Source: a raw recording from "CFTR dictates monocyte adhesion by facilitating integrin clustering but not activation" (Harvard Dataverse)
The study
The authors ask how CFTR, the channel mutated in cystic fibrosis, affects monocyte adhesion. In this assay, monocytes are perfused through a flow chamber with or without the chemokine CCL2 and with 0, 10 or 50 µM CFTR inhibitor, on three experiment days.

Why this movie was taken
It is one of several fields recorded without CCL2 (inferred from the folder label) and without inhibitor. The paper describes a coating of P-selectin and ICAM-1. The monocyte source is not recorded for this assay; other folders use human blood monocytes. The image is greyscale transmitted light with DIC-like relief and no fluorescent label, so integrins cannot be seen. The dark band at the top appears to be the channel wall. Flow is right to left (inferred). The single panel is 512 x 512 px, about 0.97 µm per pixel (inferred). It has 200 frames, 0.3 s apart, 0 to 59.7 s; every third raw frame is shown, without registration or shading correction. Shear stress and time since perfusion began are unknown. Cell density varies between fields. 'Rolling' names the assay, not each cell's behaviour.

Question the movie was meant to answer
How do monocytes behave on this surface under flow without CCL2 or CFTR inhibitor: which pass, roll, stop or detach, and does the number on the surface change?

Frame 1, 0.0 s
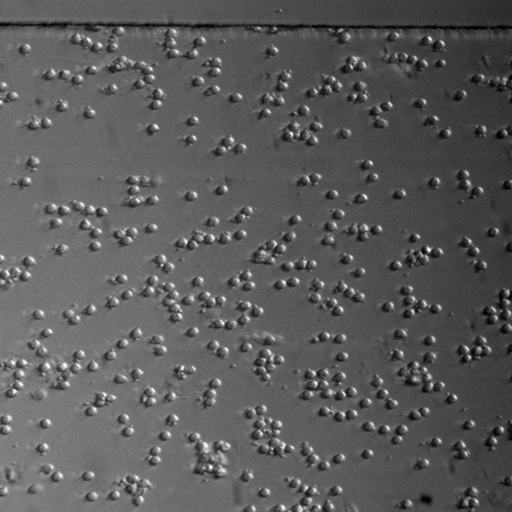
Monocytes from the flowing suspension have already settled on the chamber floor in large numbers, a few hundred in this field, before the recording starts. In other work, PSGL-1 on monocyte microvilli forms short-lived bonds with P-selectin, so a cell pushed by flow rolls as bonds break at its rear and form at its front. The integrins LFA-1 and Mac-1 bind ICAM-1 and can stop the cell, but normally only weakly until a chemokine such as CCL2, acting through CCR2, switches them to high affinity. With neither CCL2 nor CFTR inhibitor here, the movie probes the baseline: how far selectin bonds and resting integrins alone hold these cells against flow.

Nearly all the monocytes are round, about 10–12 µm across and sharply relieved, with no flattened, spread cells evident, which fits rolling or early arrest rather than crawling. Many sit in chains and clusters, perhaps because bound cells capture passing ones through L-selectin and PSGL-1, or because they arrived clumped. The small bodies stuck to some cells are possibly platelets or fragments. A few blurred cells lie out of focus, probably above the surface. One frame cannot separate rolling cells from arrested ones; displacement over the next frames will.

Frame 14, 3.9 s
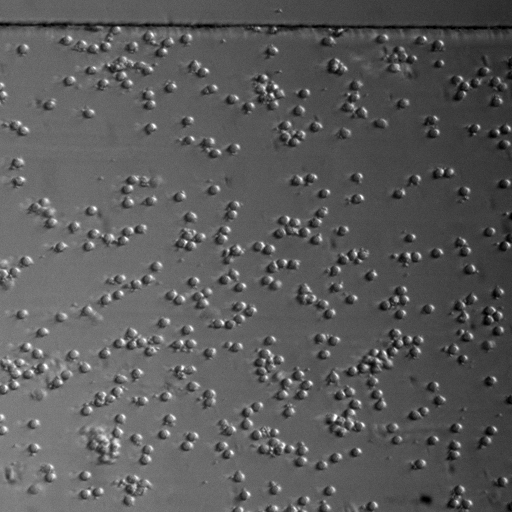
Most single monocytes are held but not locked to the surface: over 3.9 s many creep downstream at roughly 1–4 µm/s while others scarcely move, and flow is confirmed right to left. This spread fits P-selectin rolling with pauses, perhaps lengthened by resting integrins on ICAM-1, although a few seconds cannot separate a pause from firm arrest.

Multicellular clumps travel faster, roughly 25–40 µm/s, and change shape as they go. They probably reach farther into faster fluid, so more drag falls on the few cells touching the floor. One clump slows from about 20 to 3 µm/s beside resident monocytes and draws out into a slanted chain, with more cells joined at its upstream end. This supports both earlier explanations for the chains: arriving clumps and cell-to-cell capture, probably through L-selectin–PSGL-1. Brief streaks suggest unbound cells passing overhead. The surface population shows no obvious net change, as cells shift and regroup.

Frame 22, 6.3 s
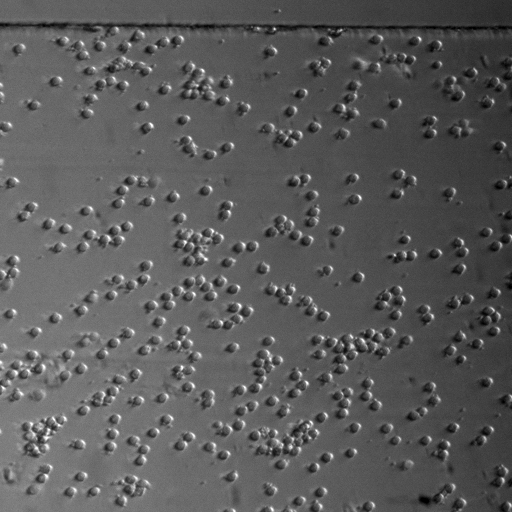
Clump movement is now clearly stop-and-go, and resident monocytes act as brakes. One clump in the lower middle of the field stays nearly in place until 5.4 s, jumps roughly 30 µm downstream within 0.3 s, then almost halts against resident cells. The far-downstream clump, initially blurred, slows from nearly 100 µm/s to about 10 µm/s or less, and its cells become distinct by 4.5 s. It has probably settled closer to the floor, gaining selectin contacts and losing drag. Near the channel wall, another clump slows beside a resident pair. Braking where cells meet strengthens the case for cell-to-cell capture, although physical blocking could contribute. The microscope is refocused between about 4.8 and 6.3 s, so the new ringed look of every cell is not a change in the monocytes.

Single monocytes vary more than the earlier 1–4 µm/s: some move at about 5–7 µm/s, while a few barely shift. Those few may be pausing or arrested through resting integrins; 2.4 s cannot decide. Cells gather into larger groups without flattening, and arrivals and departures leave no clear net change on the surface.

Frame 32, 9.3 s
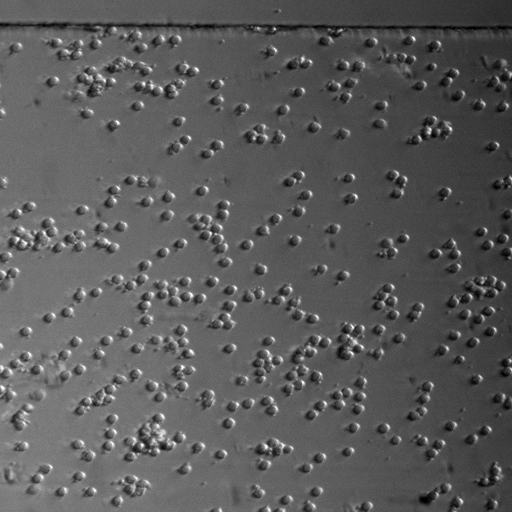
Clumps now show what limits selectin-type holding: they stick, let go abruptly, then stick again. One mid-field clump breaks loose at about 6.9 s, covers roughly 120 µm by 7.8 s, then slows sharply near resident monocytes downstream. The lower clump rears up, tumbles, pauses near 8.4–8.7 s, then jumps another 65 µm or so in 0.6 s, apparently leaving a small group behind. Near the wall, another clump draws out into a row and splits. Probably drag overloads the few floor bonds until they fail in cascade, and tumbling brings other cells into contact. Blur during the jumps could be lifting or motion.

Size alone does not set speed, refining the first explanation: two smaller clusters in the lower field stay put throughout. Singles mostly still creep at 1–5 µm/s, one reaches about 11, and a few do not move in 3 s, so resting integrins may be holding them. Losses downstream are partly offset by a clump arriving upstream, leaving no clear net change.

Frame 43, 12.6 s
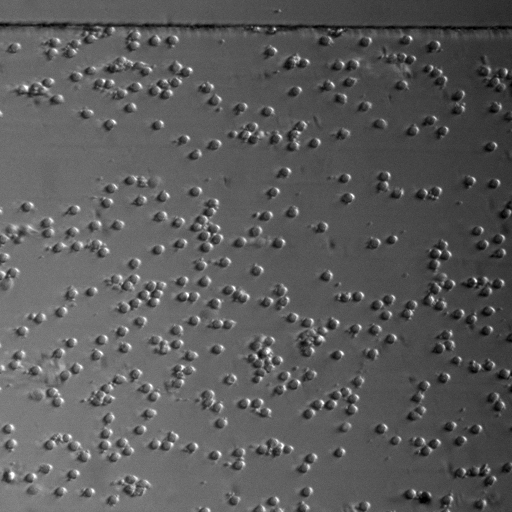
Clumps are shedding cells as they break away, so a single rupture frees some cells while others stay bound to the floor. The large lower clump tears loose after 9.3 s, moves about 55 µm between 9.9 and 10.2 s (roughly 180 µm/s), slows briefly near residents around 10.8 s, then leaves downstream, with several round cells remaining along its path. The upper clump on the upstream side jumps about 110 µm by 9.9 s, leaving about three monocytes behind, then nearly halts beside a resident group. These cells probably held enough floor bonds that their cell-to-cell links failed first. Another clump is pulled into a strand, so clumps also feed the chains seen earlier, alongside capture of passing cells.

The two compact lower clusters remain fixed, and a few singles do not shift in 3.3 s, while others roll at about 1–6 µm/s. Resting integrins may be holding the fixed cells, but longer selectin pauses remain possible. Clump departures thin the lower downstream area, yet across the field the number stays near 350, so arrivals make up the loss.

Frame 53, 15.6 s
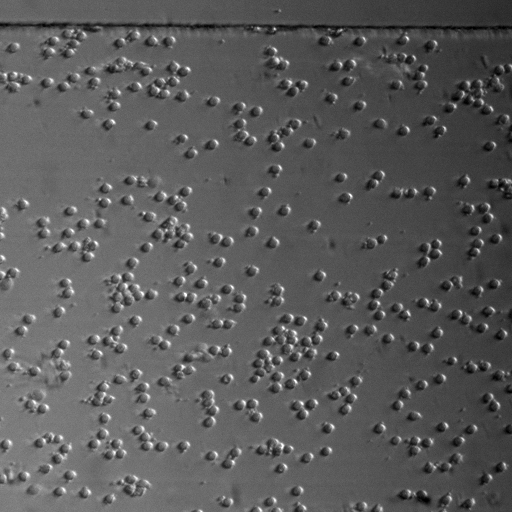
Clumps are now coming down onto the coating as well as tearing off it. The two piled-up clumps in the lower mid-field slow against each other and, by about 14 s, open from stacked heaps into a loose raft one cell deep. A clump entering upstream near the channel wall at about 14.1 s does the same within 1.5 s. Spreading out probably lets more monocytes form their own P-selectin bonds while exposing fewer of them to faster flow, so the group holds better.

That hold is incomplete. One subgroup splits from the raft between 14.1 and 14.7 s, slides some tens of µm downstream and starts to blur by 15.6 s, leaving a pair of cells at its upstream end. Most of the raft stays.

About 50 monocytes, roughly one in seven, have kept their place since about 7 s, among them the compact lower clusters and several singles, which favours arrest without proving it. Other singles creep at about 2–3 µm/s. Upstream arrivals refill the field, which still carries about 350 cells.

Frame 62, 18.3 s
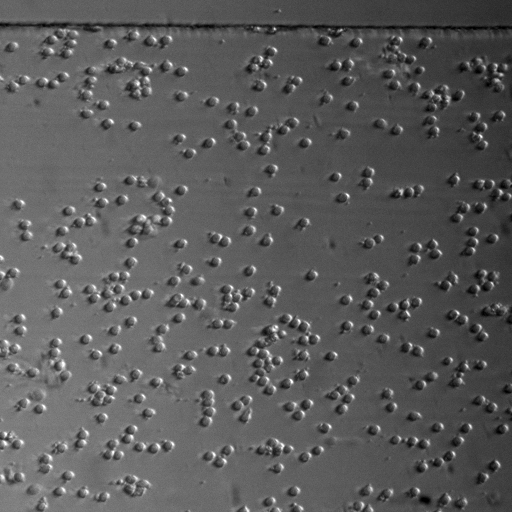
Capture and release now show up as one cycle: a group that loses its hold can be caught again. The subgroup that tore off the raft is apparently the one that travels about 170 µm by 16.2 s, then stops and sharpens beside a resident monocyte near the downstream edge by 16.5 s, where it remains. Its identity is inferred from matching path and timing. Fresh P-selectin bonds, adhesion to the resident, or both probably stop it.

The parent raft hollows into a ring. Its downstream rim barely moves while interior cells shift and crowd against it, as if the rim cells carry the load. Upstream of it, one group slips roughly 25 µm after 17.4 s, leaving several cells behind in an arc; another near the wall slips similarly.

The two compact lower clusters and a few singles have still not moved, strengthening the case for arrest without CCL2, although spreading remains absent. Other singles creep at 1–6 µm/s. New groups enter upstream, with no obvious net change.

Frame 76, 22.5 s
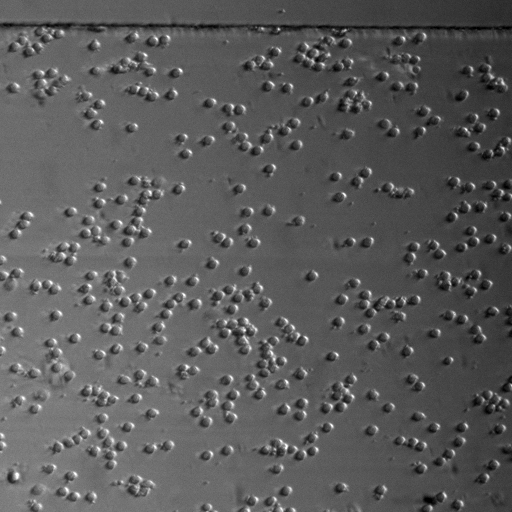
The raft's load-bearing rim has given way, supporting cascade failure of shared bonds. Cells pile against its wall-facing side by 18.6 s, then string out downstream. Their leaders reach a resident pair by about 20.4 s and stall, and followers pack behind them into a tight cluster by 22.5 s. The rest of the ring collapses inward and slips more slowly. When a few rim cells lose their P-selectin bonds, neighbours probably inherit the drag, until fresh floor bonds, cell-to-cell adhesion or blocking restores the hold.

Elsewhere, a heaped clump unfolds into a slanted chain by 19.8 s, and one near the wall advances about 80 µm, then almost halts after 21.9 s.

The field itself jolts about 4 µm upstream around 18.9 s, so raw displacements slightly understate rolling; the raft was already piling up, so the jolt did not start its collapse. Corrected, singles range from nearly still to about 4–5 µm/s. The two compact lower clusters remain fixed, consistent with arrest without CCL2. New groups replace departures, with no obvious net change.

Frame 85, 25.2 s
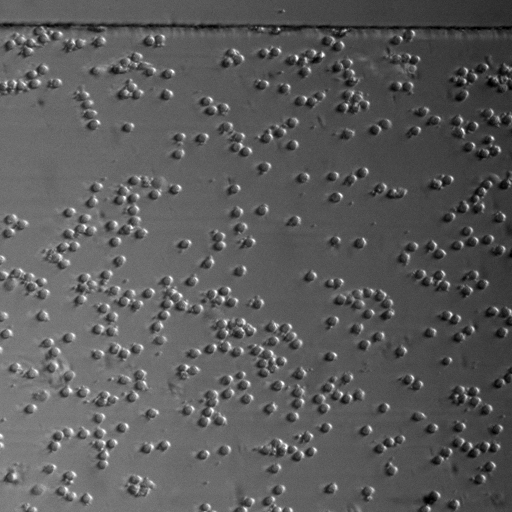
Clumps mostly slide and flatten over this interval instead of tearing away, suggesting that enough cells keep floor contact for bonds to reform as others break. The heap downstream of the old raft opens by 23.4 s into a layer about one cell deep and drifts roughly 20 µm by 25.2 s. A compact group upstream, in the lower field, does the same at about 8 µm/s, and a row of monocytes bends into an arc around a cell that barely moves. Both fit the earlier idea that spreading out shares drag among more P-selectin bonds.

The tight cluster left by the raft holds its core, but several cells on the side away from the wall peel off and line up behind a slower pair, so its shared bonds fail at the margin.

The field is now steady. Singles move at 0 to 5 µm/s, one perhaps near 10. The two compact lower clusters and several singles remain fixed and round. New groups enter upstream, with no obvious net change.

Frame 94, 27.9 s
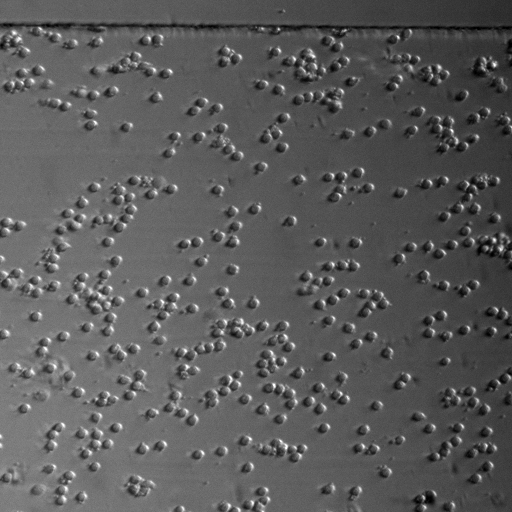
Clumps have resumed breaking loose, and the coating plus resident monocytes recapture them within a fraction of a second. One on the upstream side near the wall balls up at 25.8 s and appears to be the blurred group about 85 µm downstream by 26.1 s; by 26.4 s extra cells crowd a resident group farther along its path. Lower down, a row of about four cells jumps roughly 65 µm between 26.4 and 27.0 s, leaving at least one behind, then moves less than 10 µm by 27.9 s with no resident directly ahead. That argues against simple blocking; fresh P-selectin bonds probably stopped it.

A compact clump entering after about 25.8 s slows beside a row of nearly still monocytes. Near the wall, another splits, with its front part halting downstream and its rear staying heaped.

Singles mostly move at 0–5 µm/s. The cores of the two lower clusters remain fixed and round, still consistent with arrest without CCL2. Arrivals and recapture leave no obvious net change.

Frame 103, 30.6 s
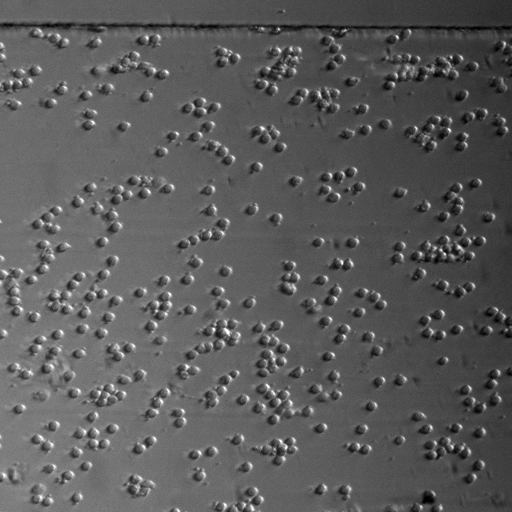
Clumps are mostly being caught and spread out over this interval. The compact clump that entered upstream advances about 40 µm, opens into a raft one to two cells deep, and nearly halts by 29.4 s. Near the wall, another unfolds and merges with residents. Both support drag being shared among more floor bonds, with neighbours adding hold.

Resident monocytes also seed chains: three cells drift into a nearly motionless pair and stop as a row by 30.0 s, while farther downstream a slanted group breaks and packs against a small cluster by 30.6 s. Failure continues alongside: a downstream heap loosens and splits, its leading cells slipping away from laggards.

One monocyte, now clear of neighbours, tapers toward its upstream side. It has kept its place since the recording began and already showed the taper by about 3 s, so not every held cell is round. Such a steady shape fits stretching by drag against a rear anchor better than ongoing polarization, though an already polarized cell is possible. Singles still move at 0–5 µm/s. One compact lower cluster is unchanged; the other keeps its core as edge cells shift around it. The surface population shows no obvious net change.

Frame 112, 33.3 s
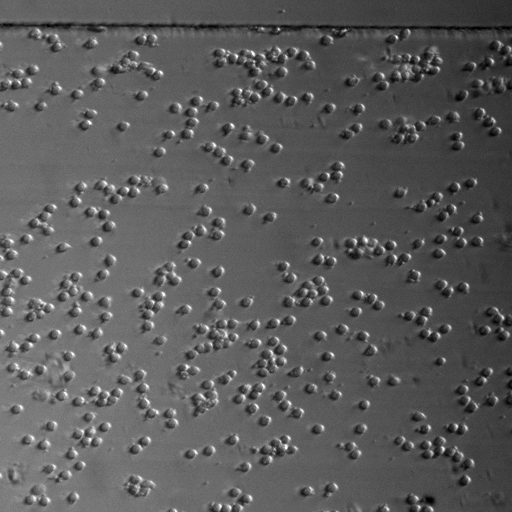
A raft that has been caught and spread can be lost again: the drag-sharing layer that had nearly halted piles up from its upstream side by 31.2–31.5 s, then tumbles about 70 µm downstream, leaving several cells on its path. By 33.0 s it fans out around a single resident monocyte, then partly heaps again. Rear cells probably ride over bound leaders, moving into faster flow and overloading fewer P-selectin bonds, so spreading only delays release.

Two ring-shaped groups fail more gently, their upstream cells sliding into a slower downstream side. Near the wall, one heap unrolls onto a resident foursome and slows. Another blurs at 33.0 s, advances about 25 µm in 0.3 s and sharpens by 33.3 s, with a row of shed cells behind, probably a brief lift and recapture.

Singles still move at 0–5 µm/s. The tapered monocyte keeps its place and shape, so its hold outlasts a brief snag, though it has not spread. One compact lower cluster is unchanged; the other shifts only at its edges. No net loss is obvious.

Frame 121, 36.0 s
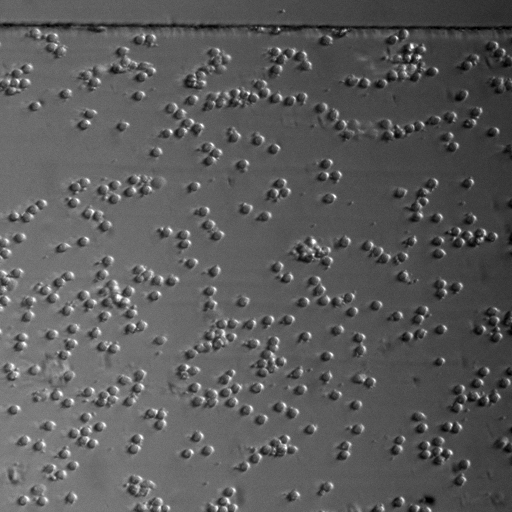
A breakaway clump now dislodges bound monocytes as well as being braked by them. The mid-field heap blurs by 34.2 s and appears about 70 µm farther on 0.3 s later (over 200 µm/s), shedding several cells, then nearly halts around 34.8–35.1 s. It lunges again into a resident group downstream, and by 36.0 s the two have merged into a tall heap that has slipped roughly 20 µm further. The residents probably inherited its drag on top of their own, so their P-selectin bonds failed too: neighbours can add hold or add load.

A nearby cluster blurs briefly, advances about 25 µm and re-forms as a stable row, another probable lift and recapture. Toward the wall, a heap unspools into a curved chain about 150 µm long that joins cells downstream; cell-to-cell adhesion probably bears that tension. The earlier raft keeps sliding at about 20 µm/s, shedding trailing cells.

Singles still move at 0–5 µm/s. The tapered monocyte stays fixed while a neighbour rolls past about 13 µm. Both compact lower clusters keep their cores, and no net change is obvious.

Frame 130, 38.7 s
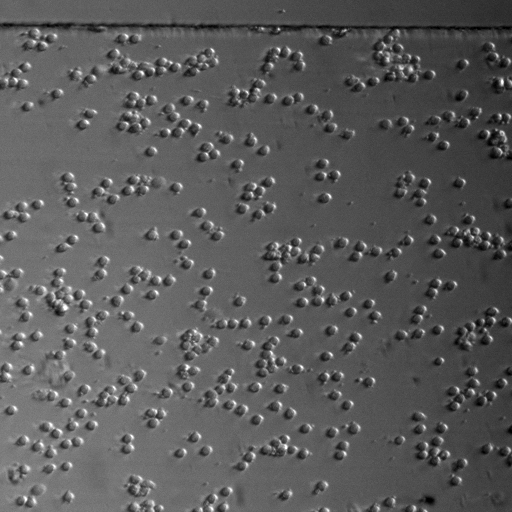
A chain of monocytes holds only as long as its weakest links do. The curved chain near the wall breaks in the middle: its cells gather into a cluster by 36.6–36.9 s, then mostly leave, while both end segments stay. By 38.7 s about ten new cells sit roughly 180 µm downstream, probably recruited from this cluster and from a row along its path. This limits the earlier idea that cell-to-cell adhesion can bear the tension.

The merged downstream heap moves in stick-slip: it slips about 20 µm by 36.6 s, slows to about 8 µm/s until 37.8 s, then speeds up to roughly 30 µm/s. Resident monocytes and fresh P-selectin bonds probably delay it without stopping it. Another heap separates from a row that stays bound, rounds up and nearly stops by 38.4 s, while the mid-field heap spreads out.

The tapered monocyte is still fixed as its rolling neighbour comes almost into contact. One compact lower cluster and the other's core hold. Singles keep to 0–5 µm/s, and new upstream groups leave no obvious net change.

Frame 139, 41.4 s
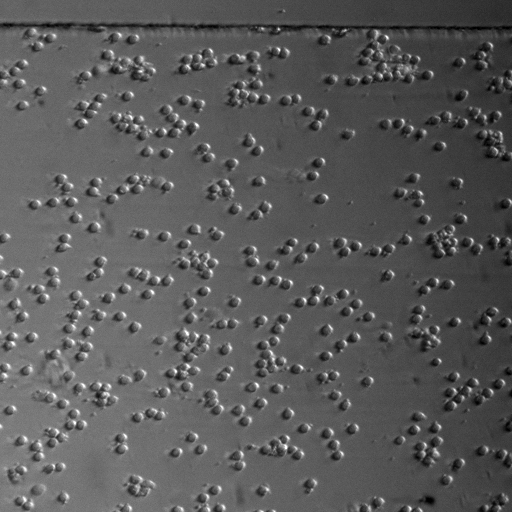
Bonds under a clump clearly fail repeatedly, yet each failure is often followed by recapture. The mid-field heap blurs by 39.0 s, slows to under 10 µm/s from 39.6 to 40.2 s, jumps about 30 µm in the next 0.3 s, then nearly stops against a resident monocyte by 41.4 s, leaving several cells upstream. Fresh P-selectin bonds and the resident probably share this braking. The downstream heap is not retained: it tears loose by 39.0 s and leaves the field.

Residents again cut both ways. A small blurred group reaches three bound cells by 39.6 s and stalls, but by 41.4 s a blurred streak lies downstream and only two sharp cells remain, so a resident was probably swept off. Upstream, a row piles up around 40.5 s and then opens.

The tapered monocyte stays fixed as its neighbour rolls alongside, so contact does not dislodge it. One compact lower cluster and the other's core also hold. Singles keep to 0–5 µm/s, and there is no obvious net change.

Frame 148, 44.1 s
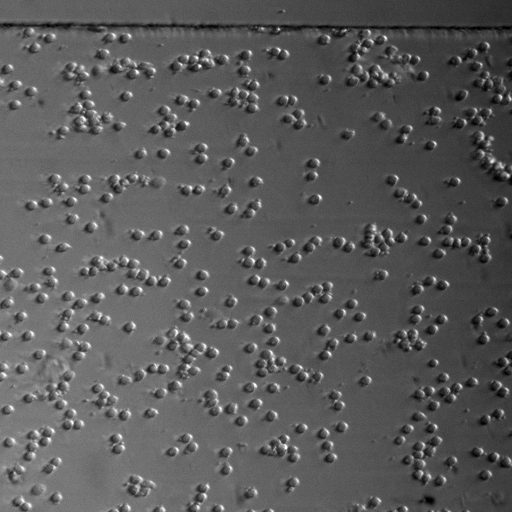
Residents can halt a breakaway clump without being swept off, the outcome opposite to the last interval. A mid-field clump on the downstream side holds until about 42.6 s, then slips roughly 75 µm by 43.8 s, leaving several cells behind. It passes alongside a row of four bound monocytes and stops as a chain touching them, while the row shifts only a few µm. Those four probably have enough P-selectin bonds, perhaps backed by resting integrins, and the arrivals share the load by bonding for themselves.

Toward the wall, a heap splits from its row, lunges about 25 µm after 42.6 s into a resident group and nearly stops. Closer still, a few cells blur, then sharpen about 50 µm downstream by 44.1 s, another probable lift and recapture. An upstream clump slips, pauses, slips again and nearly halts after about 60 µm.

The tapered monocyte stays fixed as its neighbour rolls clear, moving about 20 µm in all. One compact lower cluster and the other's core hold. Arrivals leave no obvious net change.

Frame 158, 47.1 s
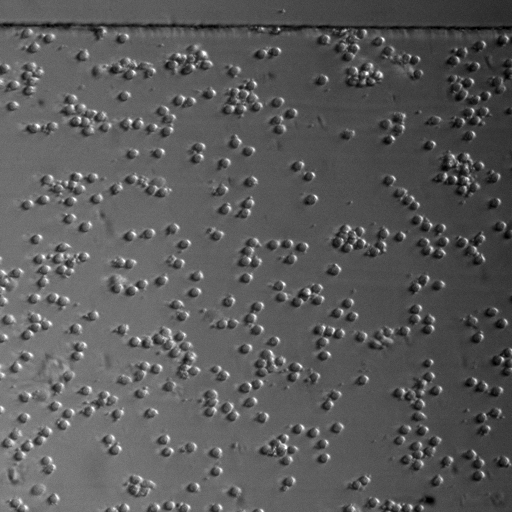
Firmly held monocytes now take on load that the clumps around them cannot carry. On the downstream side, the end of a long slanted chain heaps up by about 45.0 s, separates, and reaches the tapered monocyte by 45.6–46.2 s. There it opens into a loose group joined to residents, yet the tapered cell neither moves nor spreads. Its hold therefore survives a clump arriving beside it, which favours arrest, possibly through resting integrins on ICAM-1. The chain's remainder also breaks, and some of it blurs and piles up by 47.1 s.

Lower down, a heap opens and rejoins a bound line of cells, restoring a continuous chain. Upstream, a compact group gives way more slowly, sliding roughly 20 µm and unrolling into a row. An arriving arc collapses into a crowded raft instead, so spreading and piling remain reversible, probably as bonds at different edges fail.

Other singles move at 0–5 µm/s. One compact lower cluster and the other's core hold, with no obvious net change.

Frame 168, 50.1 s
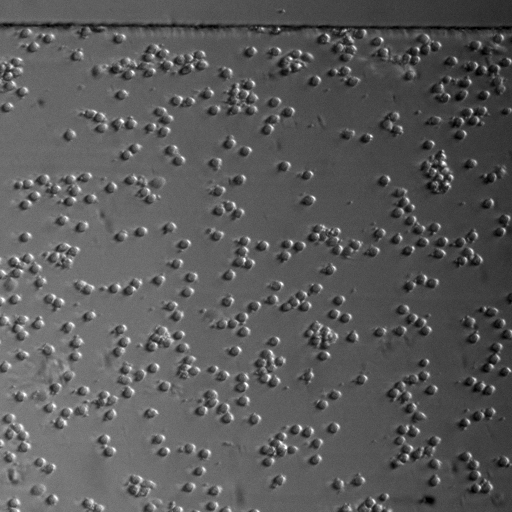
Resident monocytes are acting as temporary brakes, with different outcomes. In the middle of the field, a heap slides into a row downstream, jumps about 20 µm after 49.5 s, and by 50.1 s has packed around roughly three residents that shift only slightly. Its passage opens a gap in the row, so floor bonds probably hold better than cell-to-cell links. Farther downstream, nearer the wall, a group slows beside a bound pair from about 47.7 to 48.6 s, but by 49.2 s most of the group and the pair have gone. Drag shared with the newcomers probably exceeded what the pair's P-selectin bonds could bear.

A clump near the wall moves about 70 µm in lurches, blurring briefly at 48.0 s and leaving a few cells behind. Another unrolls into a slanted chain as its upstream end lags. A large upstream clump instead tightens while sliding at about 8 µm/s.

One compact lower cluster and the other's core hold. Singles still mostly creep. The floor now carries about 390 monocytes, some 10% more than during the first 20 s, mainly because dense groups keep entering upstream.

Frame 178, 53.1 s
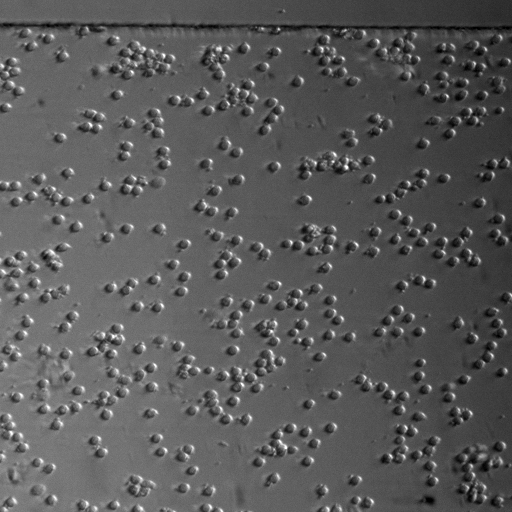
Spreading onto the coating only delays failure again. The upstream clump that had been tightening opens into a raft by 51.6 s, then partly blurs by 52.5 s and shifts about 60 µm downstream in 0.9 s. It leaves a slanted row of roughly six monocytes behind, so their floor bonds outlasted their links to the clump. By 53.1 s the rest is drawn out along the flow, its leading end beside a resident that has barely moved. Fresh P-selectin bonds and adhesion to that resident probably slow it.

Near the wall, another clump lurches about 75 µm. The upstream part of the row ahead blurs at 52.2 s and packs into a crowded raft by 52.5 s, probably dislodged by arriving cells but caught again. Lower down, cells peel from a group and line up behind a nearly still monocyte, which seeds a chain.

Singles still range from nearly still to about 5 µm/s. One compact lower cluster and the other's core hold, and a blurred group enters upstream; no net change is obvious.

